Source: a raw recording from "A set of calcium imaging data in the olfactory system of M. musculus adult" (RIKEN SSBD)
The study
The collection uses in vivo two-photon GCaMP imaging in adult mice, from sensory neurons in the olfactory epithelium to mitral/tufted cells in the olfactory bulb, to compare activity during nasal airflow and during odors.

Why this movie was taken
It is one trial of a series on mechanosensory (airflow) responses, not picked for its content. It films olfactory sensory neuron cell bodies in the epithelium; site and odor use are inferred from the folder name "OE_odor". GCaMP (variant not recorded) brightens when calcium rises. Artificial sniffing is inferred at one cycle per 0.6 s, then probably an unnamed odor; its onset is not recorded, only estimated at about 49 s from sampled trials of the series. Both panels show the same 509 x 24 µm strip (0.66 µm per pixel). Top: fluorescence in gray. Bottom: dF/F against the 42-47 s mean: black no change, red +18%, yellow +48%, white +90% or more, blue -15%, cyan -30%. 282 frames, 0.106 s apart, each averaging 3 scans, from 30.0 to 59.8 s of a 60 s recording. No motion or bleaching correction; airflow may move tissue.

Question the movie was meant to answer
Does fluorescence in these cell bodies change during artificial sniffing or the probable odor period, and if so when and in which cells?

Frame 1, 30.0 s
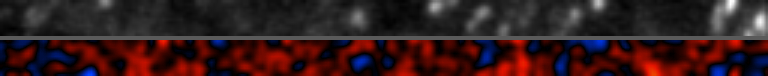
Olfactory sensory neurons are bipolar cells packed in the epithelium: each sends a dendrite to the mucus, where its cilia carry odorant receptors, and an axon to the olfactory bulb. In other work, receptor binding activates Golf and adenylyl cyclase III, and the resulting cAMP opens cyclic-nucleotide-gated channels. Calcium enters the cilia, chloride efflux adds depolarization, and firing then raises calcium in the soma, which GCaMP would report here. Each mature neuron typically expresses one receptor type, so an odor should recruit only some neighbors. Isolated sensory neurons can also respond to pressure through this cAMP pathway, so the trial asks whether airflow alone drives these cells before the probable odor adds a chemical stimulus.

For now, no neuron stands out as active. Scattered somata, roughly 8 µm across and clustered toward one end of the strip, shine above dim neighbors, but resting brightness probably reflects GCaMP level, basal calcium and focal depth as much as activity. Relative to the later 42–47 s reference, the tissue is mostly slightly raised, in a mottled pattern that does not follow the cell bodies; some bright somata even fall below it. Noise, small tissue shifts or slow bleaching could explain this, and one frame cannot show whether any cell follows the sniff cycle.

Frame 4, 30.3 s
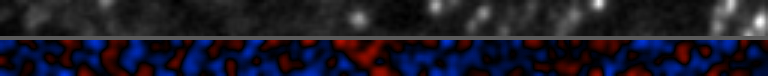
No sensory neuron shows a calcium response across this half sniff cycle. The same somata stay bright, and none rises and holds above its neighbors. What changes is the whole strip: the mild elevation at 30.0 s is mostly gone one frame later, and the tissue then flickers around the reference, ending slightly below it.

A drop within about 0.1 s, spread over dim tissue and ignoring cell borders, is hard to explain by neurons switching off. Cells must pump calcium out and GCaMP must release it, which for most variants takes several tenths of a second or longer in somata. A brief tissue movement is more likely. At 30.0 s the isolated soma and one at the cluster's edge lie about 10% below reference while others lie 10–15% above it, as if the focal plane cut the same cells at a slightly different depth. Airflow, breathing or pulse could cause that. So the slow bleaching suggested earlier does not explain this elevation. Only repetition every 0.6 s would tie it to the sniff cycle.

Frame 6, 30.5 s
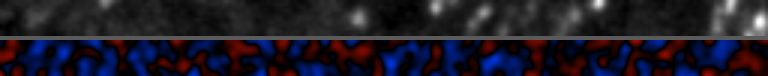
No sensory neuron responds as this sniff cycle nears its end. The same somata keep their brightness and positions, and the patches of rise and fall rearrange from frame to frame without staying on any cell. A somatic calcium load should outlast a single 0.1 s frame, because the cell must pump the calcium out and GCaMP must release it. Such fleeting patches are therefore probably photon noise, strongest in relative terms where tissue is dim, as in the dark gap between two somata where the change is largest.

This sets a limit: a change of roughly 10–15% in one dim neuron would be lost in a single frame. The cells may be silent, or airflow may evoke a weak cAMP-driven calcium rise that only averaging over cycles would reveal. The strip-wide elevation of 30.0 s has not returned, but a full 0.6 s has not yet passed, so its link to sniffing remains untested.

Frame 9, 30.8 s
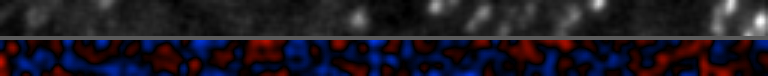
The sensory neurons remain without a detectable calcium response as the next sniff cycle begins. The same somata keep their brightness. Near one dim soma at the sparse end of the strip, the signal falls below the reference, rises above it and falls again in successive 0.1 s frames. Calcium clearance and GCaMP unbinding should be too slow for such reversals, so this supports the noise explanation.

This interval gives the first test of repetition: about 0.6 s after the strip-wide elevation at 30.0 s, the tissue shows only mixed rises and falls. That weakens a link to every sniff, though one missed cycle cannot exclude it; an irregular movement, or one timed to the animal's own breathing, is now somewhat more likely. Some dim somata in the middle of the larger cluster lie slightly above reference in several frames, but the patches change shape and stay within the flicker, so a weak airflow response remains unproven.

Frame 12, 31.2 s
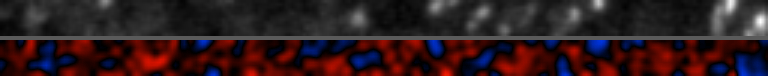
The sensory neurons still give no convincing calcium response, but the strip-wide elevation of 30.0 s has returned. The tissue sits at or slightly below reference through 31.1 s, then dim regions along most of the strip rise together within one 0.1 s frame. At the same moment somata of similar brightness move in opposite directions: the isolated one and one at the cluster's edge fall by about 7 and 12%, while two others in the cluster rise by about 9%. The same cells fell and rose at 30.0 s.

A shared calcium rise should not dim half of the cells, and blur alone should not brighten the rest. The somata also barely shift sideways. The epithelium is therefore probably moving in depth, carrying some cell bodies out of the focal plane and others into it, though weak activity in dim cells could hide beneath this.

The two elevations lie 1.2 s apart, or two nominal sniff cycles, with none evident between. Slow breathing or movement on alternate sniffs could fit, but two events cannot establish a rhythm.

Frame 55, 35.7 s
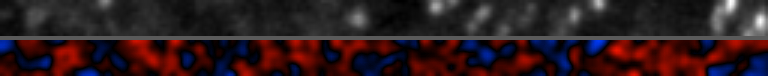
The sensory neurons still show no persistent calcium response, but the strip-wide elevation keeps returning. After 31.3 s it comes back strongly at 32.4 s, weakly at 34.6 s and again at 35.7 s, with one cycle in between too weak to pick out. From 34.7 to 35.4 s the tissue lies mostly at or below reference.

Movement again fits better than firing. As dim tissue rises at 35.6–35.7 s, the isolated soma and a bright one in the larger cluster dip. A neighboring soma in that cluster looks compact in the raised phase and streaked in the low phase, so the focal plane is probably crossing different parts of the same tissue.

The spacing is now more informative: from 31.3 to 35.7 s the peaks fit four cycles of about 1.1 s, and those at 32.4 and 34.6 s fall in the same series. That weakens the alternate-sniff explanation, which predicts multiples of 1.2 s, and favors slow breathing, though the sniff timing is itself inferred and respiration was not recorded here.

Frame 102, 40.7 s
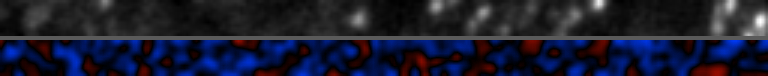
The sensory neurons have kept their resting state: the same somata hold similar brightness, and none has acquired a lasting calcium rise after many more sniffs. The strip-wide swing continues. Dim tissue starts to rise at 40.2 s toward the sparse end, is raised along most of the strip at 40.3 s, and is back near or below reference by 40.4 s. The isolated soma again dips at the peak, as do parts of the bright cluster, which supports movement over firing.

Only one clear elevation appears in 1.2 s, about two nominal sniffs, so it does not follow every sniff. Counted from 31.2 s, it fits eight cycles of roughly 1.1 s, slightly irregular, as breathing would be; in tracheotomized preparations the animal breathes independently of artificial nasal airflow, but the surgery is not recorded here.

The low phases at 40.6 and 40.7 s probably do not show inhibition, because the reference averages across raised and low phases alike.

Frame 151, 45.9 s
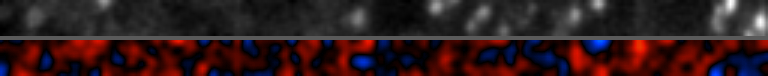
The sensory neurons remain at rest some 3 s before the estimated odor onset: none holds a calcium rise. The strip-wide swing persists, with dim tissue raised at 42.6, 43.7, 44.7 and 45.9 s, about 1.1 s apart. At 45.9 s the isolated soma and one at the cluster's edge dim while other somata and dim tissue brighten.

Enough sniffs have now passed to average over cycles. Besides the 1.1 s swing, about ±1.2% across dim tissue, a smaller ±0.8% swing follows the 0.6 s sniff period. It peaks at the same clock time in three sister trials, whereas the 1.1 s swing drifts between trials. The faster swing is therefore probably imposed by the apparatus, the slower one by the animal's own breathing.

The sniff-locked swing raises and lowers almost the same places as the breathing swing, including the dip in the isolated soma. Airflow thus probably nudges the epithelium through the focal plane. Once this shared movement is allowed for, no cell convincingly keeps a sniff-locked swing of its own; one of about ±3% should have shown, but 1–2% could still hide. In other work some sensory-neuron somata in awake mice follow individual breaths (PMC9354957), so a weak mechanosensory signal cannot be excluded.

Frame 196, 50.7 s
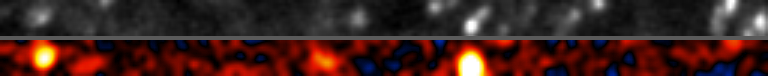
A few sensory neurons now switch into a sustained calcium response, while most stay at rest. A dim soma in the larger cluster starts first, at about 48.4–48.5 s. Its start coincides with a raised phase of the strip-wide swing, but it keeps climbing as the strip falls, passes +90% by 49.1 s and nears its plateau by about 50.3 s. A neuron near the sparse end follows at about 48.8 s and climbs more slowly, to about +50% by 49.5 s and beyond +90% by 50.2 s. Two weaker sources rise from about 48.8–49.2 s: one in dim tissue beside the isolated soma, without a sharp cell body and so perhaps an out-of-focus neuron, and a fainter patch near the sparse-end cell.

These signals persist through low and raised phases, so movement cannot explain them. The soma touching the strongest responder gains only about 10%, possibly its neighbor's light, as expected if an odor activates only neurons with a matching receptor. The same sources start at 48.4–50.3 s in three sister trials, the strong one always first. That ties the response to a timed stimulus rather than spontaneous firing, though a change in airflow is not excluded. The first rise slightly precedes the estimated 49 s onset, itself inferred from such signals. The climb spans several sniffs without clear falls between them: calcium probably accumulates faster than each cell can clear it. The different delays could reflect receptor affinity.

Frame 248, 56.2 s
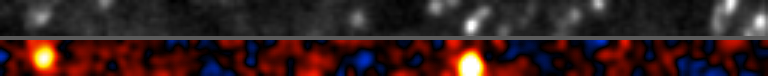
The same responding neurons reach their peak and begin to recover within this interval, and no new cell clearly joins them. The strongest responder plateaus at about 51.3–53.5 s, near four times its resting fluorescence, and is lower by 56.2 s; the dF/F display hides this because it stays above +90%, and the gray image also saturates at the cell's core. The sparse-end cell climbs to over three times its resting level at about 52 s, then loses roughly a third of that rise by 56.2 s, back near where it stood at 50.7 s. Neither falls clearly with each nominal sniff.

The source beside the isolated soma peaks near +30% around 52 s and drops to less than half by 56.2 s. The faint patch near the sparse-end cell rises to a similar +30% and also halves, so it too is probably a weak responder.

All four sources peak at about the same time and then decline at different rates, while most unresponsive somata keep their brightness. That order of decline repeats in three sister trials, so a slow focus drift is an unlikely cause. Adaptation could explain it, since in other work calcium–calmodulin inhibits the cAMP-gated channels during prolonged stimulation (PMC7198493). Odor may equally have ended, leaving each cell to clear its calcium; the offset is not recorded.

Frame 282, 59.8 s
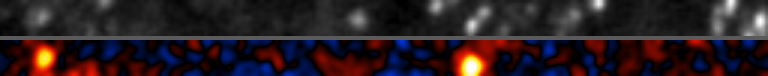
The two clear responders are still loaded with calcium about 11 s after the estimated odor onset, but their decline continues to the end. At 59.5 s the strongest keeps roughly two thirds of its peak rise and the sparse-end cell less than half; the latter has lost its palest core, and the former's saturated area has shrunk. Both are also weaker at 59.5 s than at 56.2 s, though the strip is raised both times, so the breathing-like swing alone does not explain the drop. Adaptation of the cAMP-gated channels, depletion of odor, or its removal followed by slow calcium clearance could; the offset is not recorded.

The source beside the isolated soma has sunk into the single-frame flicker and keeps only a trace, about +8% on averaging, while the patch near the sparse-end cell holds near +12%.

The strip peaks at 57.2, 58.4 and 59.5 s as the isolated soma dips again, so breathing-like movement continues. This trial therefore shows a sparse, sustained response, probably to odor. Averaged over cycles before onset, the sniff period shows up mainly as tissue movement rather than as calcium confined to particular cells, and no consistent sniff-locked ripple stands out on the raised responders.

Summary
Olfactory sensory neurons turn receptor binding into cAMP, open cation channels and fire, and the resulting somatic calcium brightens GCaMP. From 30.0 to about 48.4 s, no soma here held a calcium rise despite repeated inferred sniffs. The whole strip swung roughly every 1.1 s, with a smaller swing every 0.6 s. In both, dim tissue rose while some bright somata dipped and others brightened, with almost no sideways shift, which is better explained by movement in depth than by firing. At 48.4–48.5 s, slightly before the estimated 49 s, a dim soma in the larger cluster began to respond and passed +90% by 49.1 s. A sparse-end neuron followed at about 48.8 s and climbed more slowly, and two weak sources also rose. All peaked by about 51–53 s and then declined at different rates. At 59.5 s the strongest kept about two thirds of its peak rise, the sparse-end cell less than half, and the weak source beside the isolated soma about a quarter. Most neighbors remained at rest. Such sparse recruitment fits one receptor type per neuron, if odor was the stimulus.

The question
The movie answers partly. In the probable odor period the answer is yes: two somata respond clearly, starting at about 48.4 and 48.8 s, and two weaker sources respond too. The same sources respond in three sister trials, with first onsets at 48.4–48.7 s, so the response follows a timed stimulus. During artificial sniffing alone, no cell shows a resolvable, lasting response. Cycle averaging does reveal a 0.6 s rhythm, about ±0.7% across dim tissue and at the same clock time in all four trials. Its pattern nearly matches that of the breathing-like swing, so most of it is probably airflow moving the epithelium. A cell-confined sniff response of about ±3% should have been detected; 1–2% could still hide, and the reference window itself includes sniffing. Odor timing and airflow were not recorded and no trial without odor was available, so the movie cannot prove that odor, rather than an airflow change, caused the rise. No consistent sniff-locked modulation stands out on the sparse-end responder; the strongest cell's core is saturated.

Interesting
1. The responding neurons differ in speed and persistence. The strongest starts first and fades least, the sparse-end cell lags by about 0.3 s and fades faster, and the weak source beside the isolated soma fades most. This order repeats in the sister trials, which argues against focus drift. Receptor affinity or adaptation could differ between the cells; confidence in the pattern is good, in the cause low. Several concentrations with a recorded odor offset would test this.

2. Both clear responders were dim at rest, whereas the brightest somata stayed unresponsive. Bright cells might have high basal calcium or strong GCaMP expression, or simply lack a matching receptor. The observation is clear, but two cells cannot establish a rule. An odor panel, with a calcium-insensitive reference fluorophore to correct for expression, would separate these options.

3. Two rhythms move the strip. The 1.1 s swing changes period and phase between trials, as the animal's own breathing would; the 0.6 s swing keeps the same clock time, as an imposed sniff would. Either could mimic a weak mechanosensory response. Movement is likely, its sources less certain. Recording respiration, imaging a calcium-insensitive fluorophore and pausing the airflow would test it.

